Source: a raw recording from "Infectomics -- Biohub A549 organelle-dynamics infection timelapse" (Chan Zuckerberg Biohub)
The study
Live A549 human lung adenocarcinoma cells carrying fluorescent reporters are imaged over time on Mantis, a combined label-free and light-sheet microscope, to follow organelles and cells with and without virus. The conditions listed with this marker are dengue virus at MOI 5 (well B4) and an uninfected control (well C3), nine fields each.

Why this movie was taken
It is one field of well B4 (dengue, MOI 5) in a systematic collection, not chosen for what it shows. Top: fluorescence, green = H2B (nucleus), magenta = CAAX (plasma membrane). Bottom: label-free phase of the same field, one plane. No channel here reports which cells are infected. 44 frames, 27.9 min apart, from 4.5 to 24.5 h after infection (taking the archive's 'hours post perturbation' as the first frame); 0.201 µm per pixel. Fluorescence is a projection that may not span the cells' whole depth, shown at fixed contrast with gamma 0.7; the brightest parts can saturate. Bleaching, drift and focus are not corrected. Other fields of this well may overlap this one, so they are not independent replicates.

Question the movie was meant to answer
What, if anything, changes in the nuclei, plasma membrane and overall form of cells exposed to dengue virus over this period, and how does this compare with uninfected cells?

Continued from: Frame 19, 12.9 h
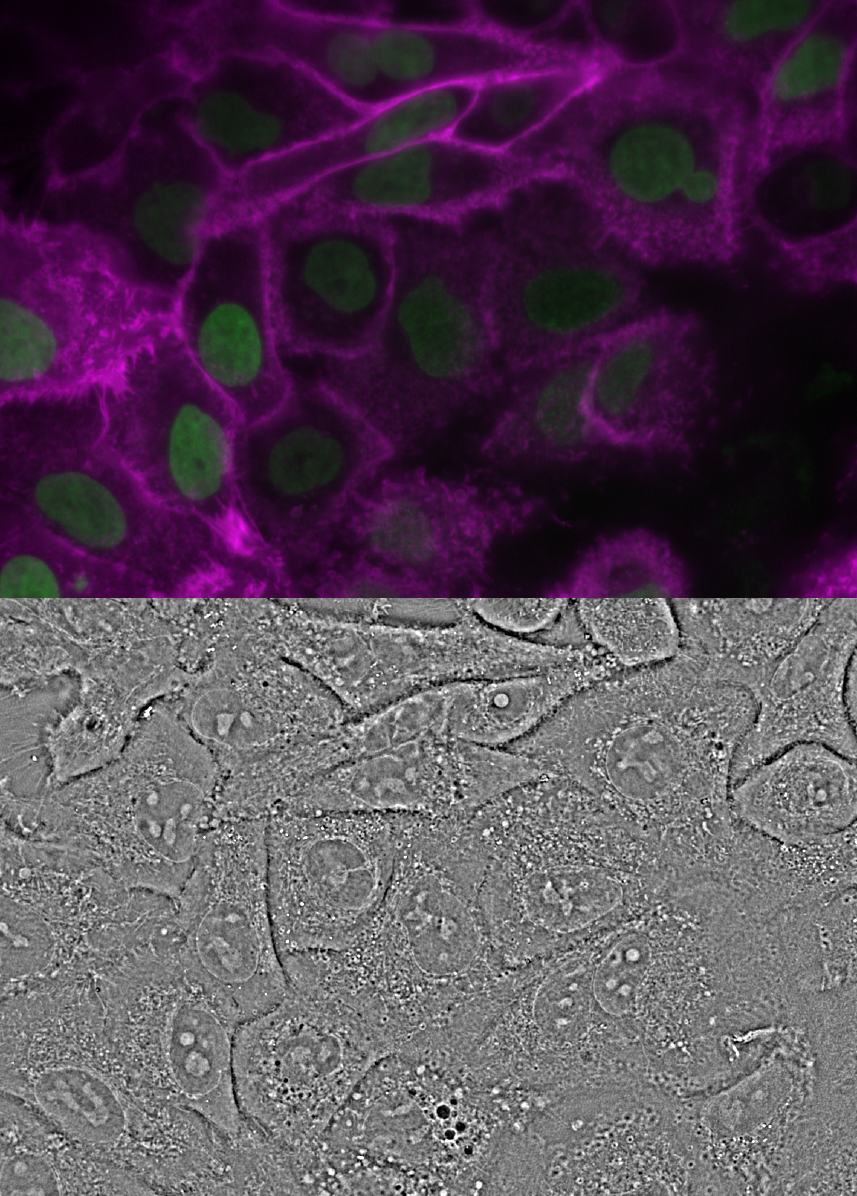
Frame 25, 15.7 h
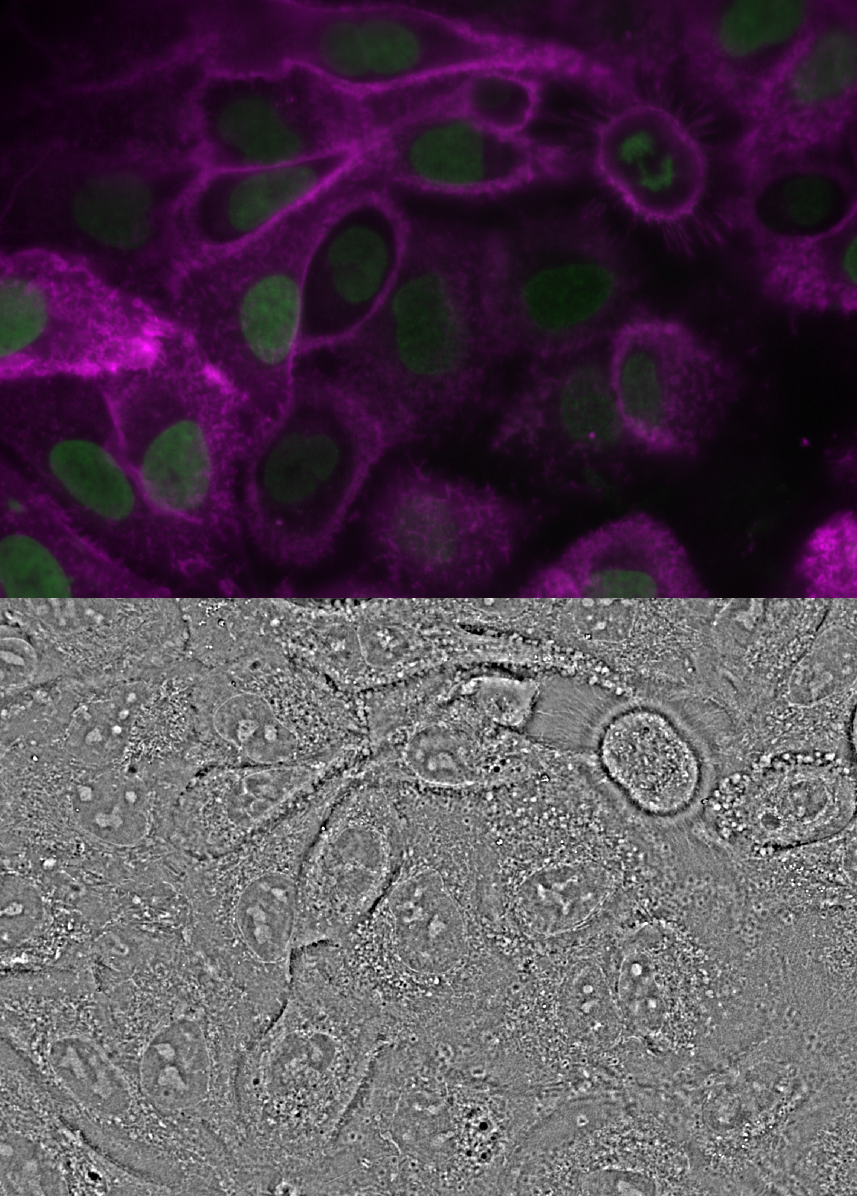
The cell with the budded nucleus has entered mitosis, the first clear labelled entry since about 7 h. Its nucleus and bud were smooth until 14.7 h. At 15.2 h H2B turned patchy and the nucleoli faded while the cell was still spread, which fits prophase. By 15.7 h it is an oval with a CAAX-lined cortex, with dense parallel retraction fibres over its old footprint. Its chromosomes form an irregular, open, ring-like array, probably prometaphase. The bud is no longer separate; whether its chromatin joined the rest is unresolved. A lobed nucleus and about 15 h of exposure therefore did not block mitotic entry, though this cell may be uninfected.

A daughter born at the upper edge by 6.4 h shrinks instead. Its CAAX outline contracts from about 190 to 60 µm² between 12.9 and 14.3 h, its nucleus drops out of view, and it stays small without blebbing. Neighbours may be squeezing it up out of the plane, or it may be sick; its sister stays spindle-shaped with a whole nucleus.

Contacts keep remodelling: one central cell pulls in its corners and becomes oval, and the tethered CAAX tuft at lower left detaches after 14.7 h. Beside the mitotic cell, a weakly labelled neighbour gains a rim of round bodies from 15.2 h, either blebs or vacuoles. This could be stress or contact loss; dengue cannot be assigned.

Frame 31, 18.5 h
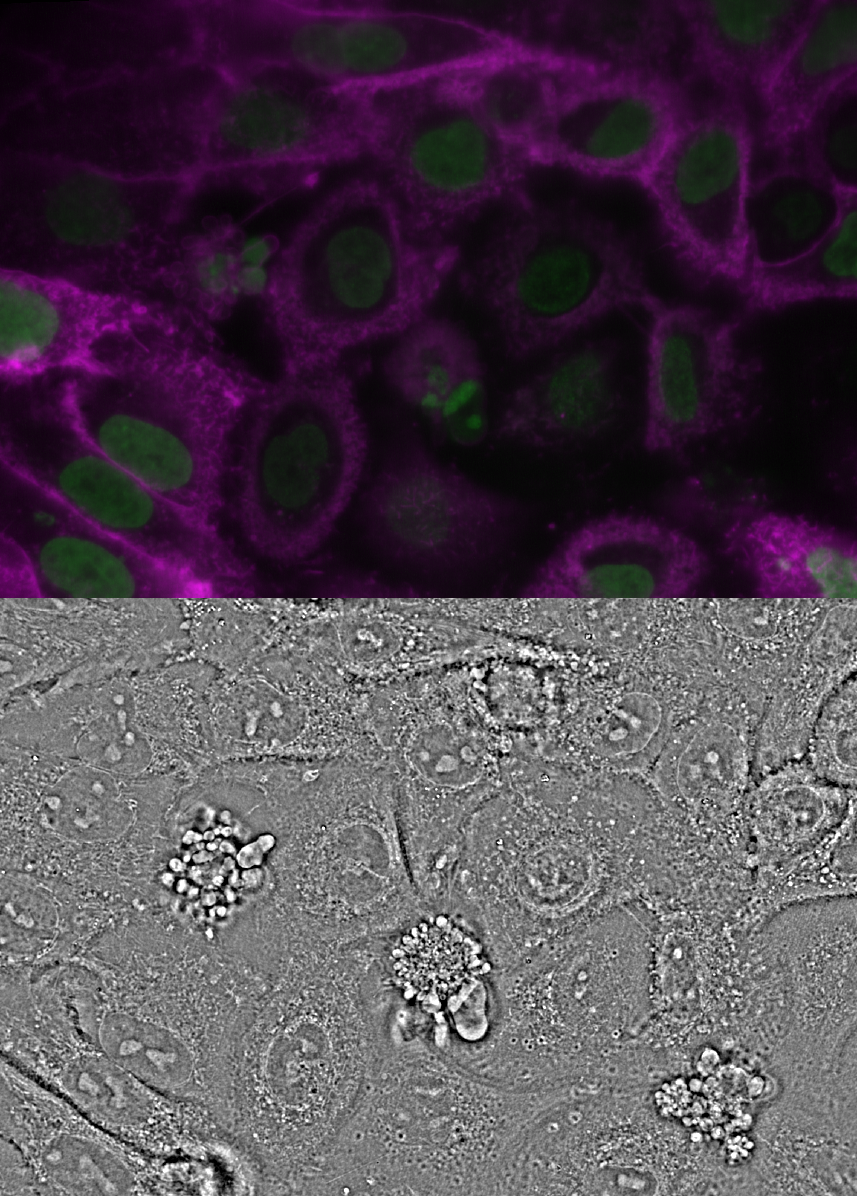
Cells have begun to die by apoptosis, the first clear deaths in this field. The central cell still had a whole nucleus at 17.1 h. By 17.5 h it had rounded up and blebbed around shrunken H2B, and by 18.0 h its chromatin had broken into dense globules, as expected of caspase-driven collapse. A weakly labelled cell near the gap was blebbing by 18.0 h. Another labelled neighbour went from an intact nucleus at 18.0 h to H2B fragments in a blebbing cluster at 18.5 h. The two sisters born at the upper edge by 6.4 h also fail together. At 18.0 h the spindle-shaped one has lost its nucleus and collapsed into a granular body, leaving fibres over its footprint, while the shrunken one rounds up and roughens. A state shared since their birth could explain this timing, as could local signals.

Not every contraction is fatal so far. The cell beside the central corpse pulls in and its nucleus drops from about 210 to 140 µm² between 16.1 and 18.0 h, but stays smooth and whole. The adjacent oval cell spreads, probably into vacated space. The formerly budded cell divided by 16.1 h into two daughters with whole nuclei and no visible bud. Its neighbour's round bodies largely cleared.

Three uninfected fields imaged the same way show no such blebbing by 18.5 h, whereas two other fields of this dengue well had it by 17.1 h. That favours an effect of virus exposure over phototoxicity alone, though only one well of each was compared.

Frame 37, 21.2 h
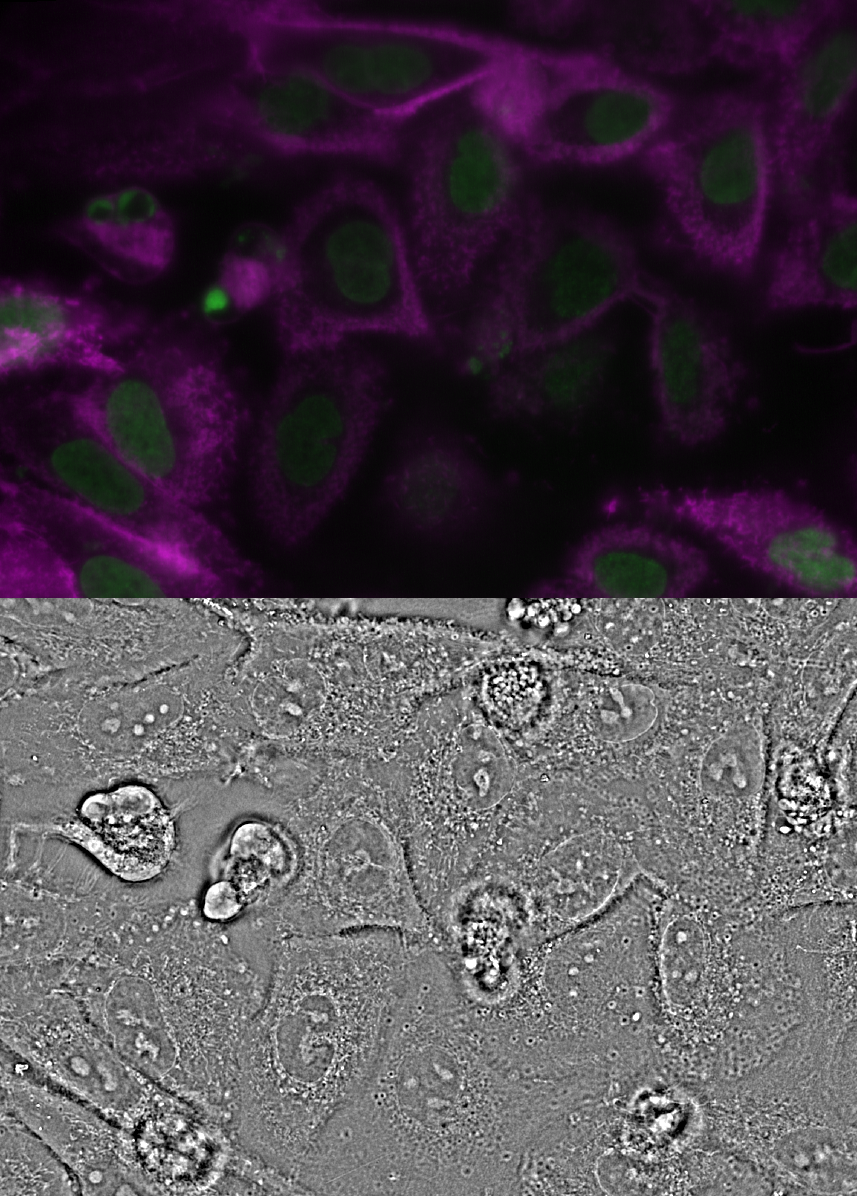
Apoptosis is spreading while the surviving cells stay intact and close over the gaps. At the right edge, the weakly labelled cell that had carried a rim of round bodies at 15.2–15.7 h kept a visible nucleus at 18.5 h and was a blebbing ball with condensed H2B by 18.9 h, so that rim may have been an early sign of trouble. Near the left edge, a flat cell kept its nucleus until 19.4 h, then retracted on thin fibres by 19.8 h. By 21.2 h its H2B lines hollow shells, probably chromatin pressed against the walls of fragments or blebs. Under the upper seam, the shrunken sister has become a granular mass by 18.9 h and then compacts into a ball, completing the loss of that pair. Two further bodies are probably dead cells: one at the lower-left seam, rounded since 17.1 h and now lumpy, and one blebbing at the upper edge by 21.2 h.

The earlier corpses are entering a slower phase. In the left one, many small blebs gave way to a few large ones and H2B packed into a bright ball, suggesting late apoptosis with swelling. H2B fades from the central corpse through breakdown, leakage or loss of focus. The neighbour that had contracted beside it recovers, its nucleus back to about 200 µm² by 19.8 h, and it meets another survivor along a new border.

Survivors keep smooth nuclei and nucleoli, so death is cell by cell. This could reflect uneven infection or different progress of infection, which no marker here reports.

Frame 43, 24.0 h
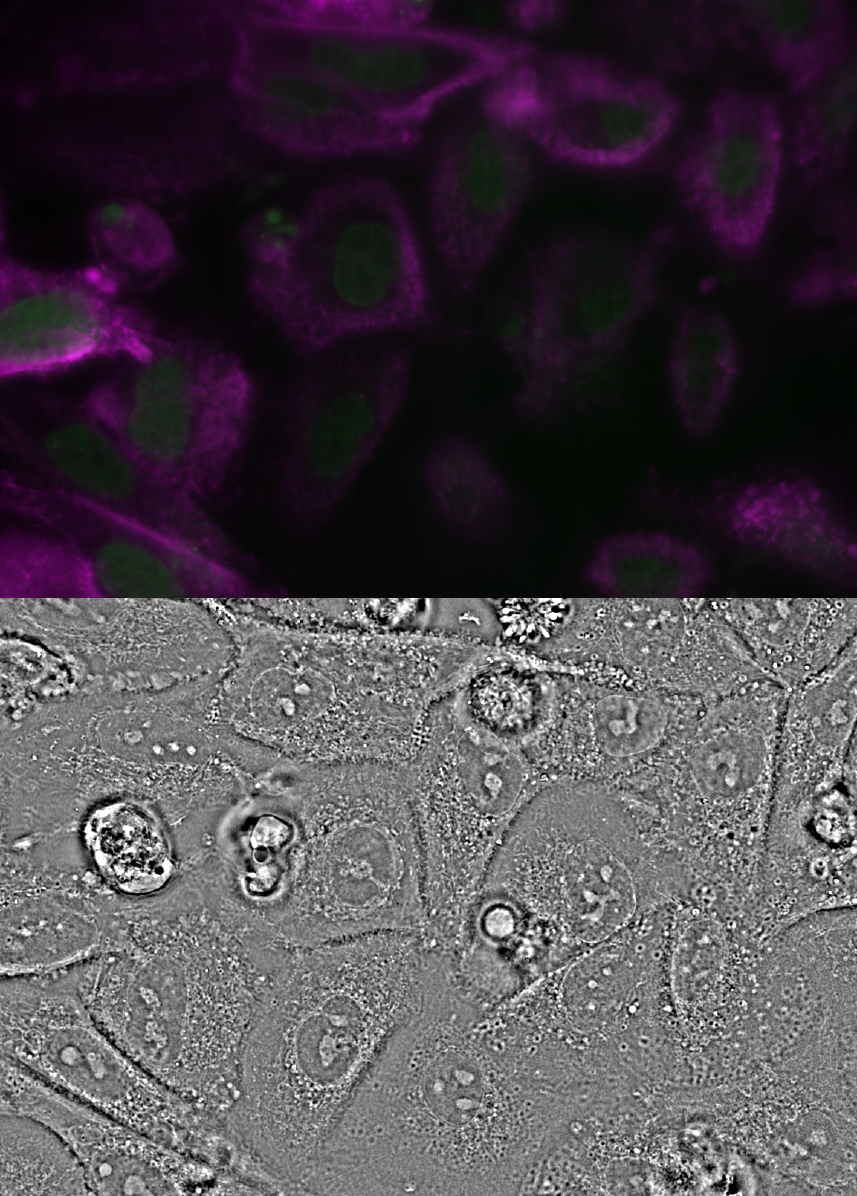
The deaths seen earlier are moving into late corpse breakdown, with no new labelled cell clearly dying by 24.0 h. In the left pair, one corpse's H2B-lined shells collapse to a faint spot by 22.6 h as it rounds into a granular oval. The other keeps its dense H2B ball until 22.6 h, dims by 23.1 h and has lost it by 23.6 h, leaving small globules against a healthy neighbour. Rupture or DNA digestion would explain this, though drift out of focus could contribute. Epithelial cells can engulf such fragments, but uptake is not resolved here.

The central corpse shrinks to a round bleb and granules while the adjacent survivor spreads a broad, smooth lamella around it, probably reclaiming space. A granular, ruffled mass at the left edge at 24.0 h may be another death.

Survivors keep whole nuclei and distinct nucleoli in phase. Uninfected cells imaged on the same schedule also fade strongly overall, so the field-wide H2B and CAAX dimming is mainly bleaching, with some loss of focus at 24.0 h. Breakdown of this kind is absent from the uninfected fields examined, so dengue exposure is the likelier cause, although infection of any one cell is not shown.

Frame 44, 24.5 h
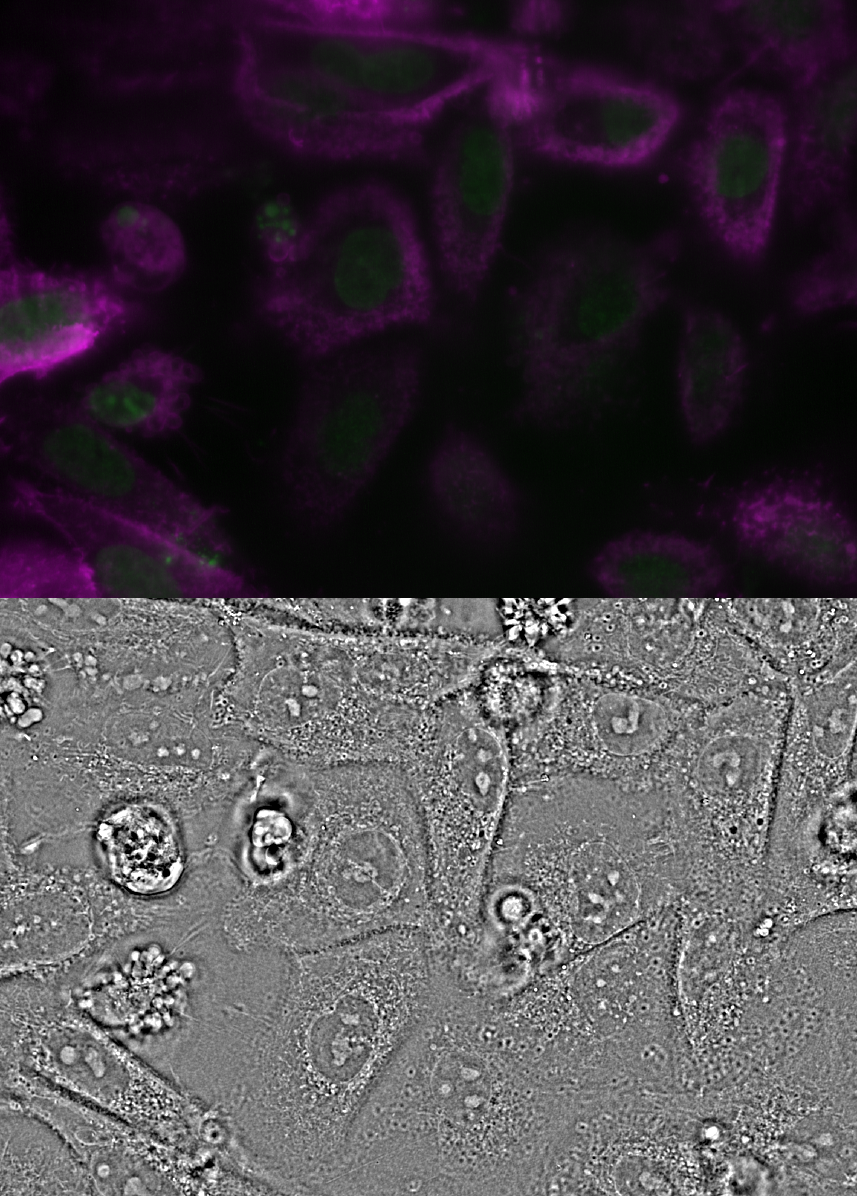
Another labelled cell has entered apoptosis, so death is continuing at the end of the movie. In the lower-left group, a cell that was flat at 24.0 h, with a large smooth nucleus and clear nucleoli, has retracted into a small, heavily blebbed body by 24.5 h. CAAX rings outline the blebs and faint fibres cross its former footprint. Its nucleus is much smaller and H2B has condensed into bright patches within a still-continuous outline. This fits early apoptosis, before fragmentation, rather than mitosis, and happened in under 28 minutes.

The left-edge mass is now a cluster of rounded blebs, strengthening the earlier suggestion of death. New H2B-positive specks by the lower-left seam lie near the body that has sat there since about 17 h and could be apoptotic debris, but their source is unresolved.

Most neighbours keep whole nuclei and nucleoli. Across the movie, labelled divisions come by 16.1 h and the clear apoptoses from about 17.5 h. At 24.5 h two other fields of this dengue well also hold many blebbed corpses, while three uninfected fields show none like them and two still contain dividing cells. This supports an effect of dengue exposure over phototoxicity alone, but one well of each and no infection marker leave other well differences possible.

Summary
A549 cells form a flat, adherent layer that keeps dividing, crawling and remodelling contacts. H2B reports chromatin, while CAAX outlines cell surfaces. Dengue would replicate out of sight in the cytoplasm.

From 5.0 to about 7.8 h, four cells rounded up, condensed their chromosomes and divided, and their daughters respread. From then until 15 h, no labelled nucleus clearly entered mitosis, and cells mainly crawled and exchanged contacts. The cell with the budded nucleus entered mitosis at 15.2–15.7 h and had divided by 16.1 h, the last labelled division seen.

From about 17.5 h, scattered cells retracted, blebbed and, where labelled, broke up or condensed their chromatin, consistent with apoptosis. By 24.5 h eight cells had died or were collapsing and about three more, mostly at the field edge, probably had. Collapse often took under 28 minutes, whereas corpses lasted hours, their H2B fading as they broke down. Survivors kept whole nuclei and distinct nucleoli, and some spread into vacated space. H2B and CAAX also dimmed across living cells, as they did in uninfected fields, so this is mainly bleaching.

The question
This movie shows what changes: early cells are spread and dividing (4.5 and 5.9 h) and still intact at 10.1 h, while by 18.5 h several are blebbing around fragmented H2B, and another labelled cell is collapsing at 24.5 h. Nuclear, membrane and shape changes are drastic in dying cells, but I saw no consistent abnormality in survivors. Most deaths came without clear warning. Two cells may have given some: one shrank from 13.3 h, over four hours before it died, and another carried a rim of round bodies about three hours before. Contraction alone is not a reliable sign, since one neighbour's nucleus shrank by a third and recovered. Notched nuclei were present from the start, and in uninfected cells too.

The comparison favours an effect of dengue exposure. Two other fields of this well began blebbing by 17.1 h and held many corpses by 24.5 h. In three uninfected fields, imaged and bleached alike, I saw no blebbing, fragmenting corpses; cells divided as late as 24.5 h, and one shrank to a small spiky ball late on. Phototoxicity alone is therefore unlikely. The limits are one well per condition, two sparser control fields and no infection marker. The timing is also early: another study saw no obvious change in A549 cells 28 h after dengue-2 infection at the same MOI, with all cells infected (PMC3966871), so strain, reporters, imaging stress or the archive's time zero may matter.

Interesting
1. A chromatin bud persisted for over 10 h, yet neither daughter visibly carried it after division (15.7–16.1 h). Mitosis may have merged its chromatin with the rest. The disappearance is fairly sure in this view; reincorporation is a guess. Volumetric imaging with lamin and centromere markers through mitosis would test it.

2. Two sisters born by 6.4 h began their collapse in the same half hour (18.0 h), although one had shrunk hours earlier and the other had not, while adjacent unrelated cells stayed healthy. Sister death times are also correlated in drug-treated leukaemia cells (PMC6303304). Shared infection or protein levels inherited from the mother could explain it, as could local signals or chance; the lineage is fairly sure, but it is one pair. Staining for dengue NS3 or double-stranded RNA after imaging, with a live caspase reporter and lineage tracking across wells, would separate these.

3. One cell carried large round bodies before dividing, and its visible daughter kept some, with CAAX rings at its edge for hours; the dark ones dwindled to a few by 17 h. They are dark in phase where dense nucleoli are bright, which leans toward watery vacuoles over lipid droplets, though focus can invert this contrast. Persistence is fairly sure, identity is not. Lipid and lysosome dyes, dextran uptake and z-stacks would identify them. Similar dark bodies appear in uninfected cells, so dengue is not needed.

